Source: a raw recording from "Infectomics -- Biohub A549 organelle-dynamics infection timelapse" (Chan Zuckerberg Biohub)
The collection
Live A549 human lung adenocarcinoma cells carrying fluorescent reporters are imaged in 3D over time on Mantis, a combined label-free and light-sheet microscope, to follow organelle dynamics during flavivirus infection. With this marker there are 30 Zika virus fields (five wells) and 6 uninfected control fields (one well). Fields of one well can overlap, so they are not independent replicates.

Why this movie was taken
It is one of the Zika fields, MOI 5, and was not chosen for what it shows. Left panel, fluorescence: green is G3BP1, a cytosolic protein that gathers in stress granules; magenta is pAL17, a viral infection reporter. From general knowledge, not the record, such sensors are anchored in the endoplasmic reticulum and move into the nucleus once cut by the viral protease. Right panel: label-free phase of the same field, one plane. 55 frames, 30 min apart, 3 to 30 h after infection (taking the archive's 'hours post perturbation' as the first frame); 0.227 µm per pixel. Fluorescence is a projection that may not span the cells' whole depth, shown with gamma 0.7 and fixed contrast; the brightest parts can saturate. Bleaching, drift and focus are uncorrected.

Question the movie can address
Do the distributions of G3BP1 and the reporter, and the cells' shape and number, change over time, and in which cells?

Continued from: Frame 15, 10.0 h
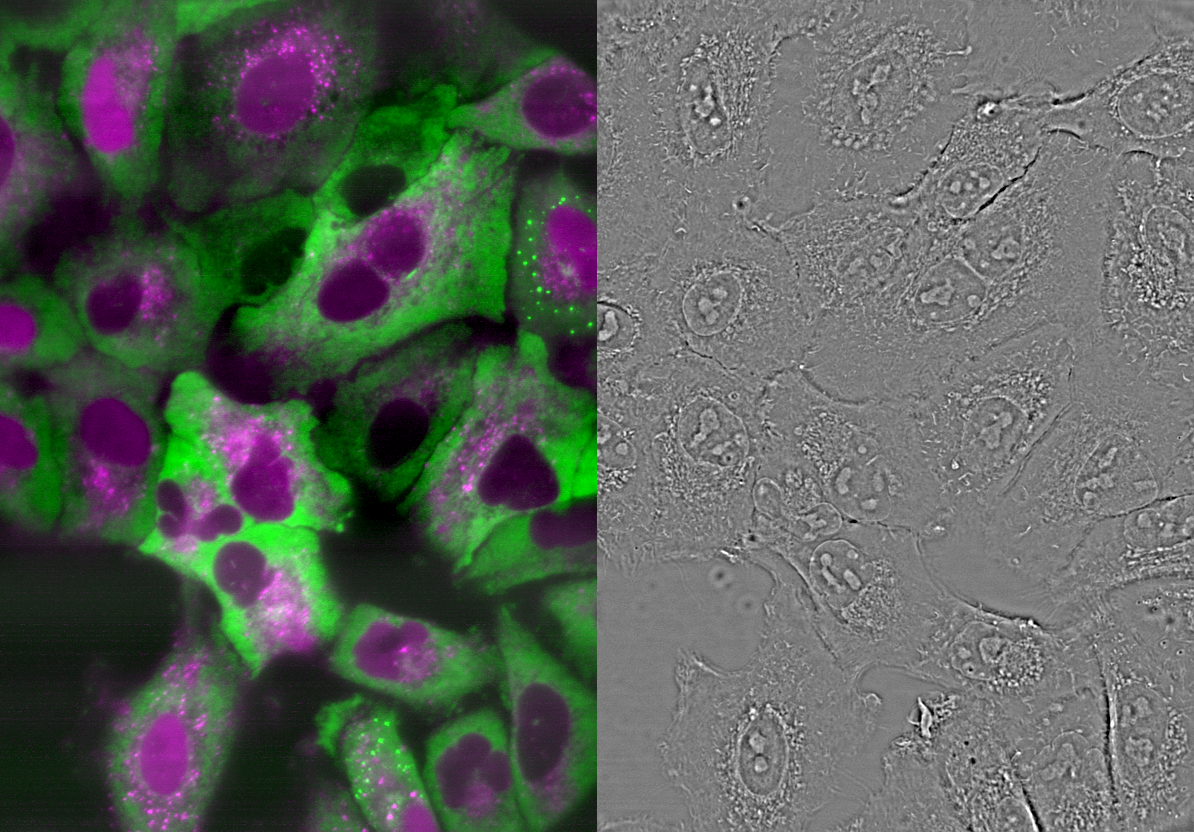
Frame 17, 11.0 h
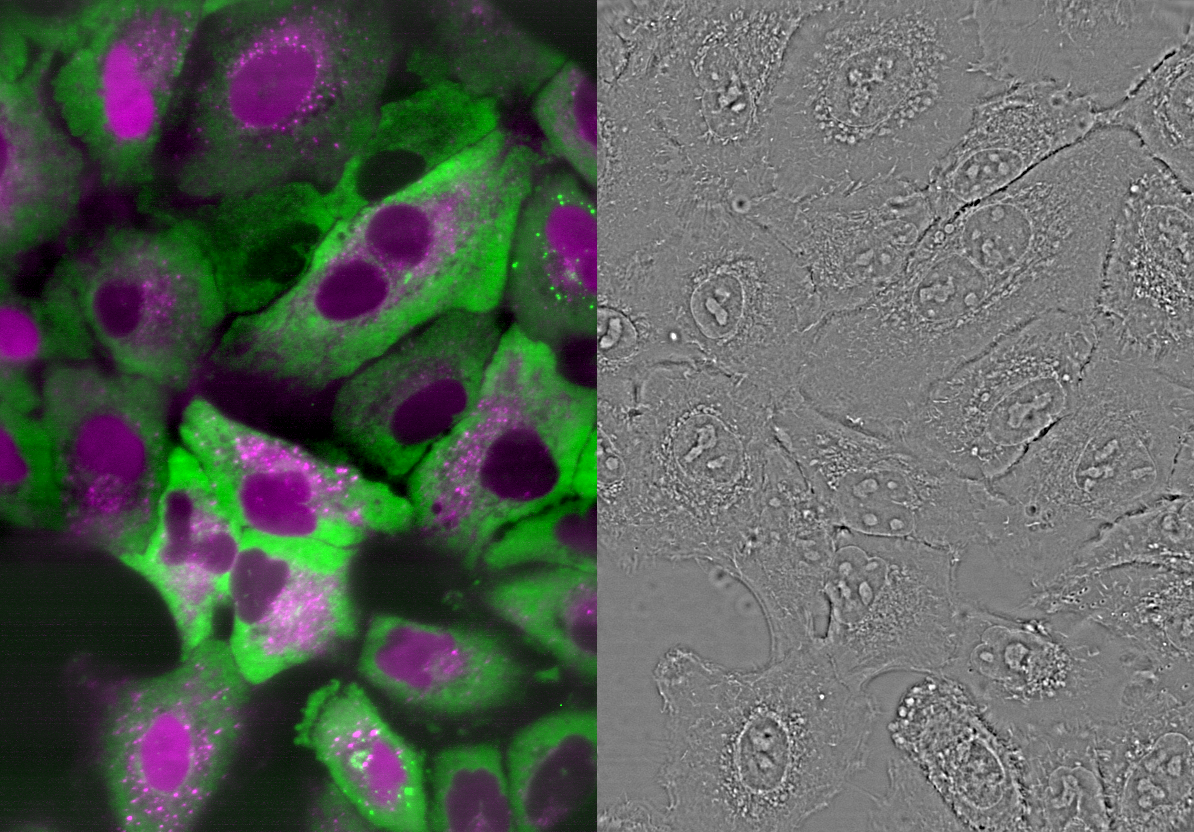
The granule-bearing motile cell is reorganising its granules rather than clearing them, while it shifts further into view. Its scattered G3BP1 foci thinned by 10.5 h, and by 11.0 h bright patches lie close around the nucleus, one ring-like. Granule fusion or transport is possible, but the cell has also drawn into a thicker, refractile body that would crowd granules together in projection. A ruffled front persists, so it is stressed but not visibly dying. pAL17 has clumped beside its nucleus, and the nuclear signal, now fully in view, sets a baseline. In the first granule cell, small foci persist, so the shrinkage seen at 10.0 h was not progressive.

The reporter is rising in more cells, at different times. The isolated cell's nucleus is now about twice as bright as at 7 h with no clear G3BP1 foci. The cell below the binucleate one, whose nucleus was almost empty at 9.5 h, has gained a weak signal, and the binucleate cell and the lobed-nucleus partner are starting to rise. The second division's lower daughter stays flat. Uneven viral entry or replication would fit such a stagger.

The margin cells, with smooth G3BP1, are closing gaps. The lobed-nucleus partner has stretched across to the pAL17-speckled sheet cell, and both daughters now meet the isolated cell, probably by protrusion and new adhesion.

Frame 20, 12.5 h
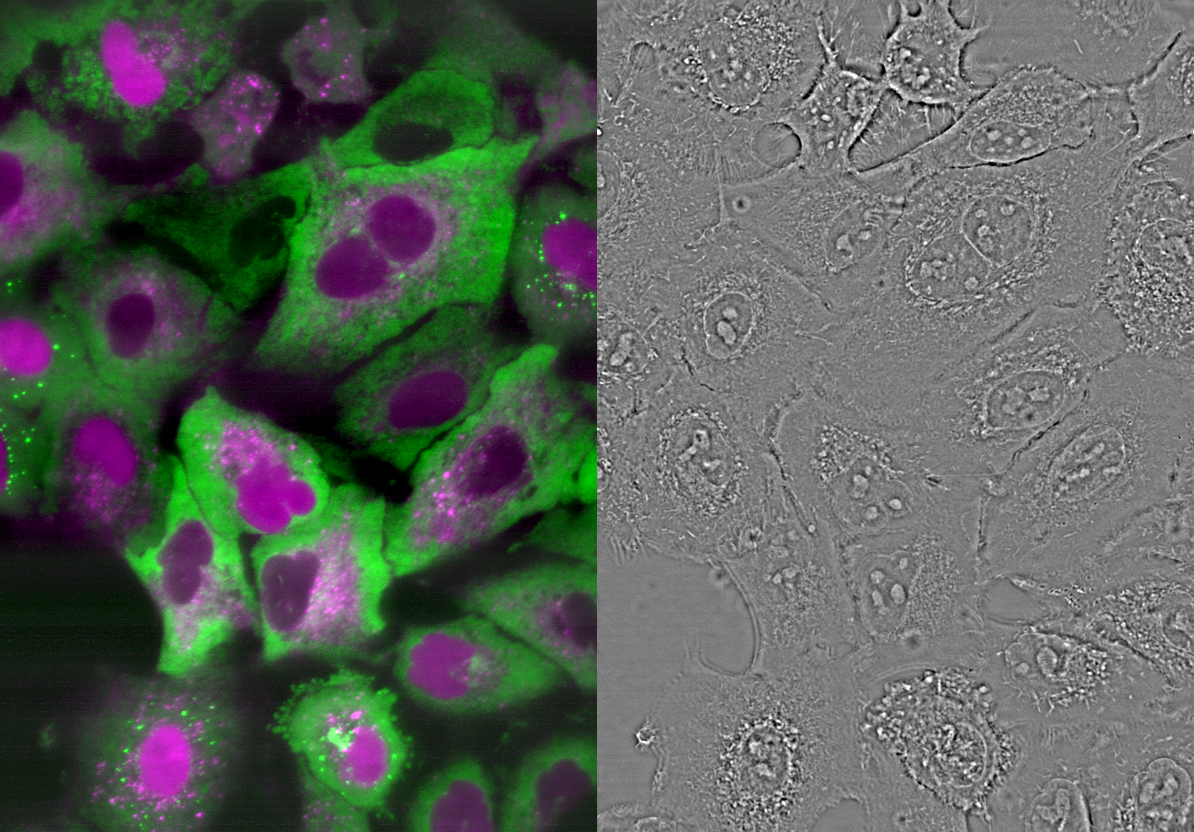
Stress-granule assembly is spreading from cell to cell while another cell still divides. Two cells at the far left edge had G3BP1 foci by 11.5 h, and by 12.0 h so did the isolated cell and the upper-left cell with a very bright pAL17 nucleus. In the upper-left cell coarse foci at 12.0 h had broken down to fine dots by 12.5 h, much as in the first cell. In the three responders whose nuclei could be followed, pAL17 had first risen two- to threefold over four or five hours from an unremarkable level, so the reporter was not simply bright from the start. The second division's daughters keep dim nuclei and smooth G3BP1. That order fits infection.

The large upper cell's nuclear pAL17 also climbed, by about half between 8 and 11.5 h. It then lost the signal by 12.0 h and became two small cells by 12.5 h. Mitotic envelope breakdown probably released the nuclear pool, so this is not reporter destruction, and the rise beforehand did not block division.

The lobed-nucleus partner withdrew from the speckled sheet cell, and its nuclear pAL17 brightened. The rise began at about 11 h while the cell was still stretched out, so shortening and thickening are not the whole cause and cleavage is the likelier reading.

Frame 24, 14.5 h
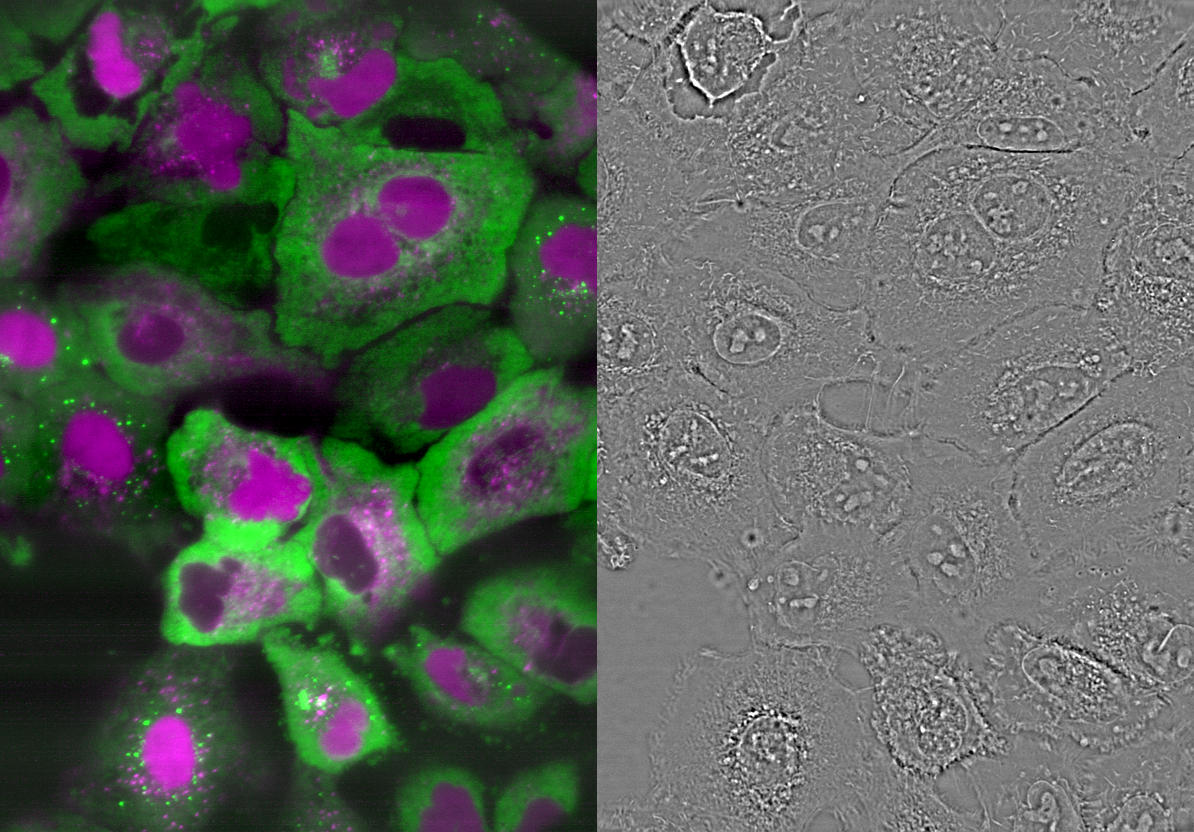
The binucleate cell is a clear candidate for viral protease activity: pAL17 has risen almost threefold since about 9 h in both its nuclei while the cell stays flat and widely spread, so thickening is an unlikely cause. The cell just below it, almost empty before 10 h, holds a weaker but real signal. The lower daughter of the second division stays dim. The binucleate cell's G3BP1 remains smooth, so any cleavage here precedes visible stress granules, perhaps because Zika restrains them.

The upper-left cell has gone a step further. Its granules, coarse at 12.0 h, were largely gone by 13.0 h, and from then pale, G3BP1-free compartments opened around its nucleus, large and sharply outlined in phase by 14.5 h. These are probably vacuoles, perhaps swollen ER; this cell vacuolates while its G3BP1 is mostly diffuse again.

Another response pairs the two signals. The left sheet cell, smooth at 13.0 h, forms scattered G3BP1 foci at 13.5 h after its nuclear pAL17 had already doubled. The small cell beside the motile granule-bearing one gains fine foci from around 14.0 h while drawing in its margin; its nucleus had brightened only slightly.

Both daughters of the upper division regained nuclear pAL17 by 13.0 h and flattened. This supports mitotic release followed by re-import; their parent's nucleus had already risen before it divided.

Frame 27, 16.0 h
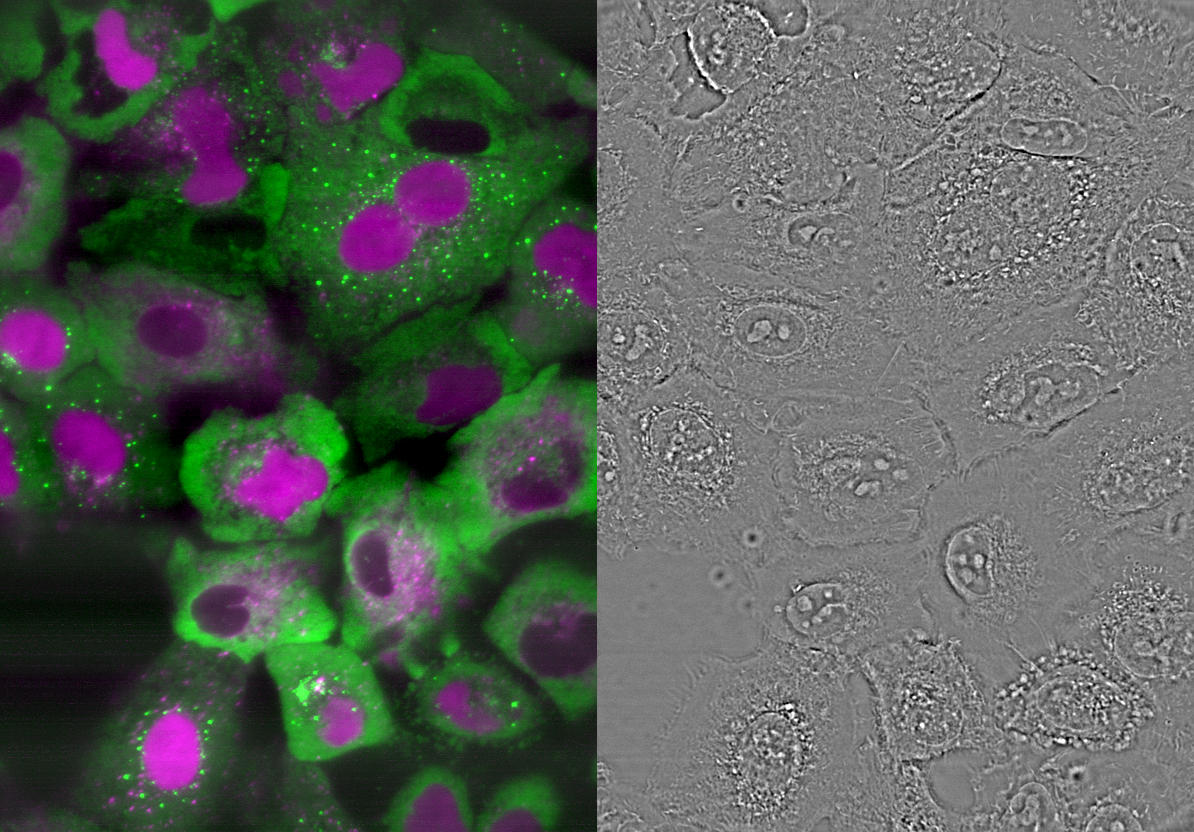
The binucleate cell has now formed stress granules, completing a sequence: its nuclear pAL17 rose first, and G3BP1 condensed later. Its cytoplasm was still smooth at 15.0 h. By 15.5 h foci were scattered throughout and the diffuse pool had dimmed, as expected if existing G3BP1 was recruited into stalled mRNA complexes. This strengthens the case for infection: viral proteins, including protease, may accumulate before RNA sensing shuts down translation, probably through PKR. Any Zika restraint on granules is therefore delayed or incomplete here. Refractile vesicles also gather around both nuclei, possibly remodelled ER or lipid droplets, although a focus shift could exaggerate them.

The cell below, with its modest pAL17 rise, remains smooth, as do the second division's daughters with their dim nuclei. The lobed-nucleus partner is a useful exception: its nuclear pAL17 is intense but its G3BP1 stays smooth, so a bright reporter does not itself guarantee granules. The first granule cell still has foci, showing a sustained stress response.

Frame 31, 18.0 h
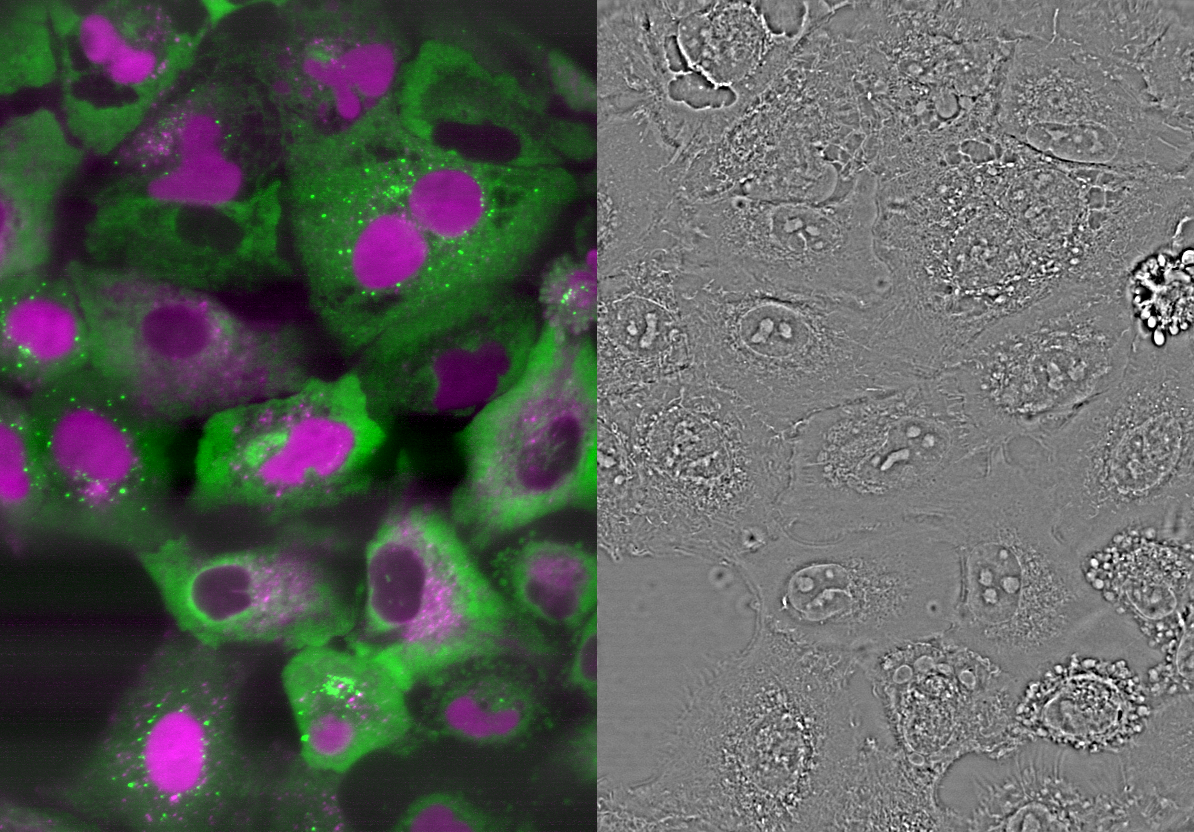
The first cell to form stress granules is dying, about eight hours after they appeared. Still spread at 17.0 h, it had collapsed by 17.5 h into a shrunken, refractile body covered in blebs, its nuclear pAL17 reduced to a small, uneven patch while G3BP1 foci persisted. Apoptosis after prolonged translational arrest is likely, but blebbing alone does not establish the pathway or viral cause.

Its neighbour further down the edge rounded smoothly by 17.0 h, and by 17.5 h two cells with beaded margins stood there, so this was division. These daughters resemble the compact cells at 3 h, strengthening their post-mitotic reading.

In the binucleate cell, granules have thinned and cluster nearer the nuclei while diffuse G3BP1 brightens, and vacuoles are opening. Small G3BP1-free spaces showed at one corner by about 17 h and lie beside both nuclei by 18.0 h, each outlined in phase. As in the upper-left cell, vacuoles follow within a couple of hours of granule assembly. Partial granule disassembly is likely, perhaps through Zika restraint or cycling PKR signalling, while nuclear pAL17 stays high. The lobed-nucleus partner instead gathers diffuse G3BP1 in its nuclear concavity, possibly near remodelled ER. The second division's daughters remain dim in nuclear pAL17 and granule-free.

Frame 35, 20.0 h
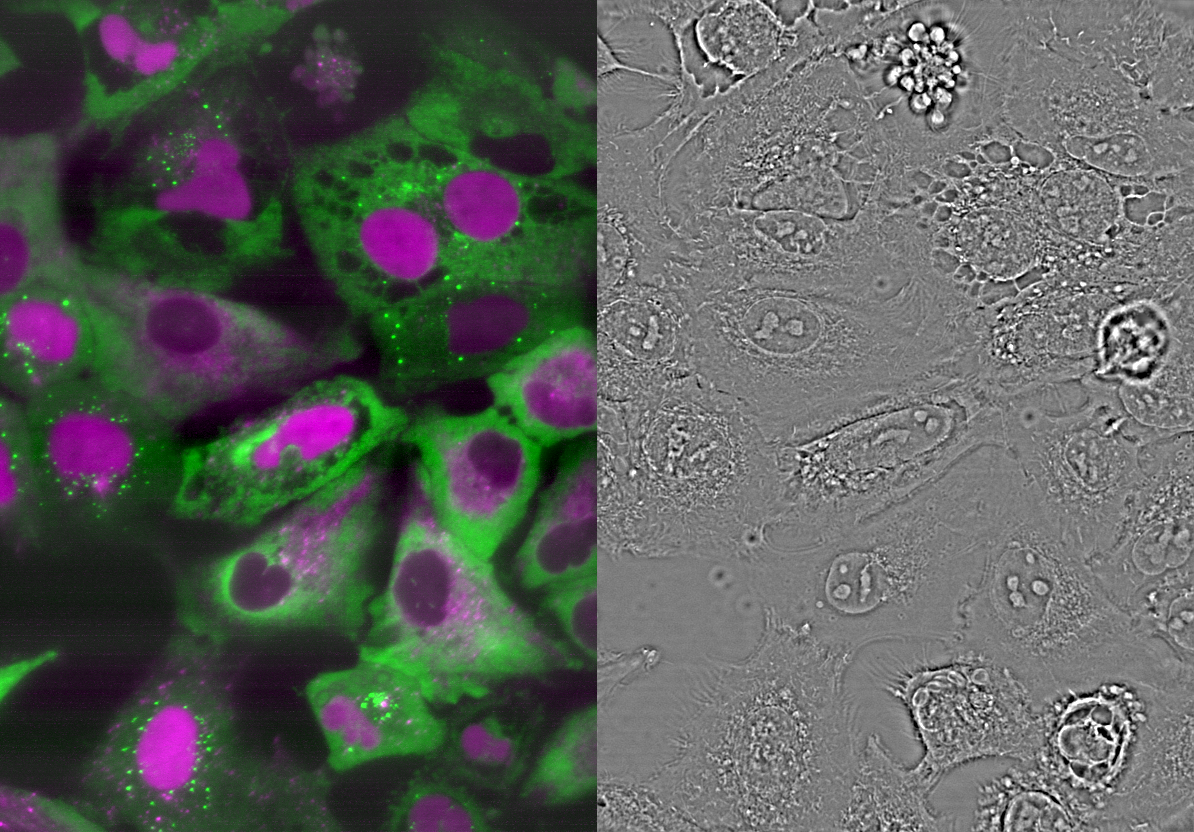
The binucleate cell is filling with vacuoles. The spaces that opened at about 17 h have multiplied and enlarged, and by 20.0 h G3BP1 is excluded from many of them around both nuclei, each outlined in phase, so they are true internal spaces rather than a focus effect. In other cells, Zika-induced vacuoles have been treated as a signature of paraptosis (PMC9555206), and swollen ER is a likely origin here. The upper-left cell has carried similar vacuoles since 13 h and is still spread. The lobed-nucleus partner shows smaller G3BP1-free spaces by 20.0 h, despite never having formed clear granules.

The cell below the binucleate one formed G3BP1 foci by 19.5 h, hours after its weak pAL17 rise, repeating the reporter-then-granule order. One daughter of the upper division, with a bright, lobed pAL17 nucleus, was still spread at 19.5 h but had collapsed into a cluster of blebs by 20.0 h, about seven and a half hours after its birth, its nuclear signal mostly lost, probably through apoptosis.

Cells with dim nuclei keep cycling: the pAL17-speckled sheet cell split between 19.0 and 19.5 h, and its daughters had flattened by 20.0 h, one of them beside the lobed-nucleus partner.

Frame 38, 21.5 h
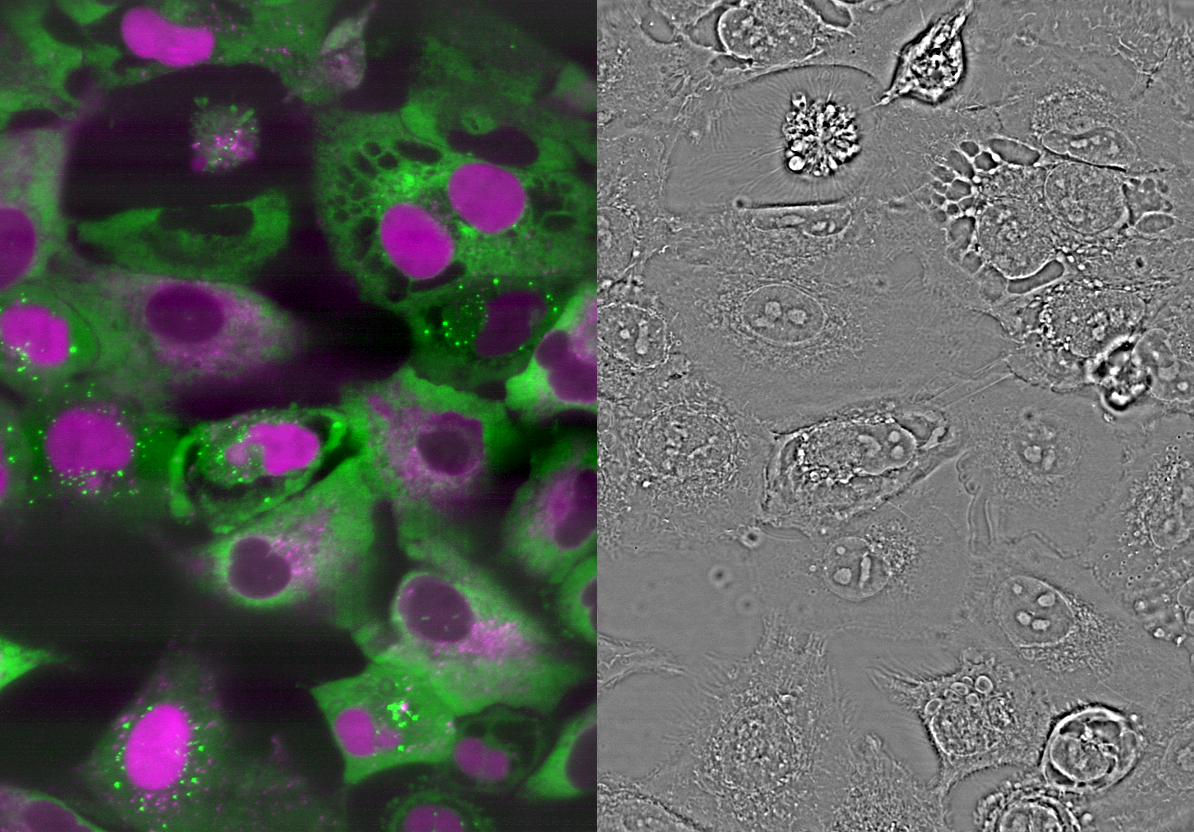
The lobed-nucleus partner has finally formed stress granules, about nine to ten hours after its nuclear pAL17 began to brighten. By 20.5 h its diffuse G3BP1, including the pool in the nuclear concavity, had condensed into foci, so my earlier exception was a delay. Vacuoles were visible half an hour before the foci, whereas in the binucleate cell granules came first; half an hour is a single sampling step, so the two events may be nearly simultaneous here. By 21.5 h G3BP1-free spaces nearly encircle the central cytoplasm, leaving a peripheral rim, probably through vacuole enlargement or fusion.

The second daughter of the upper division, also granule-bearing and with a bright pAL17 nucleus, has died, about one and a half hours after its sister. It was retracting at 21.0 h, and by 21.5 h it was a blebbed body amid radiating retraction fibres, its nuclear signal fragmented; apoptosis is likely. A patch of vacuoles had opened along its margin by 19.5 h, less extensive than in the binucleate cell. Both heirs of a cell whose nucleus brightened before mitosis have now died, which fits a shared, inherited infection, though two cells prove little.

Below the binucleate cell, granules persist and cluster nearer the nucleus as its margin retracts. The second division's daughters remain dim in nuclear pAL17, with smooth G3BP1.

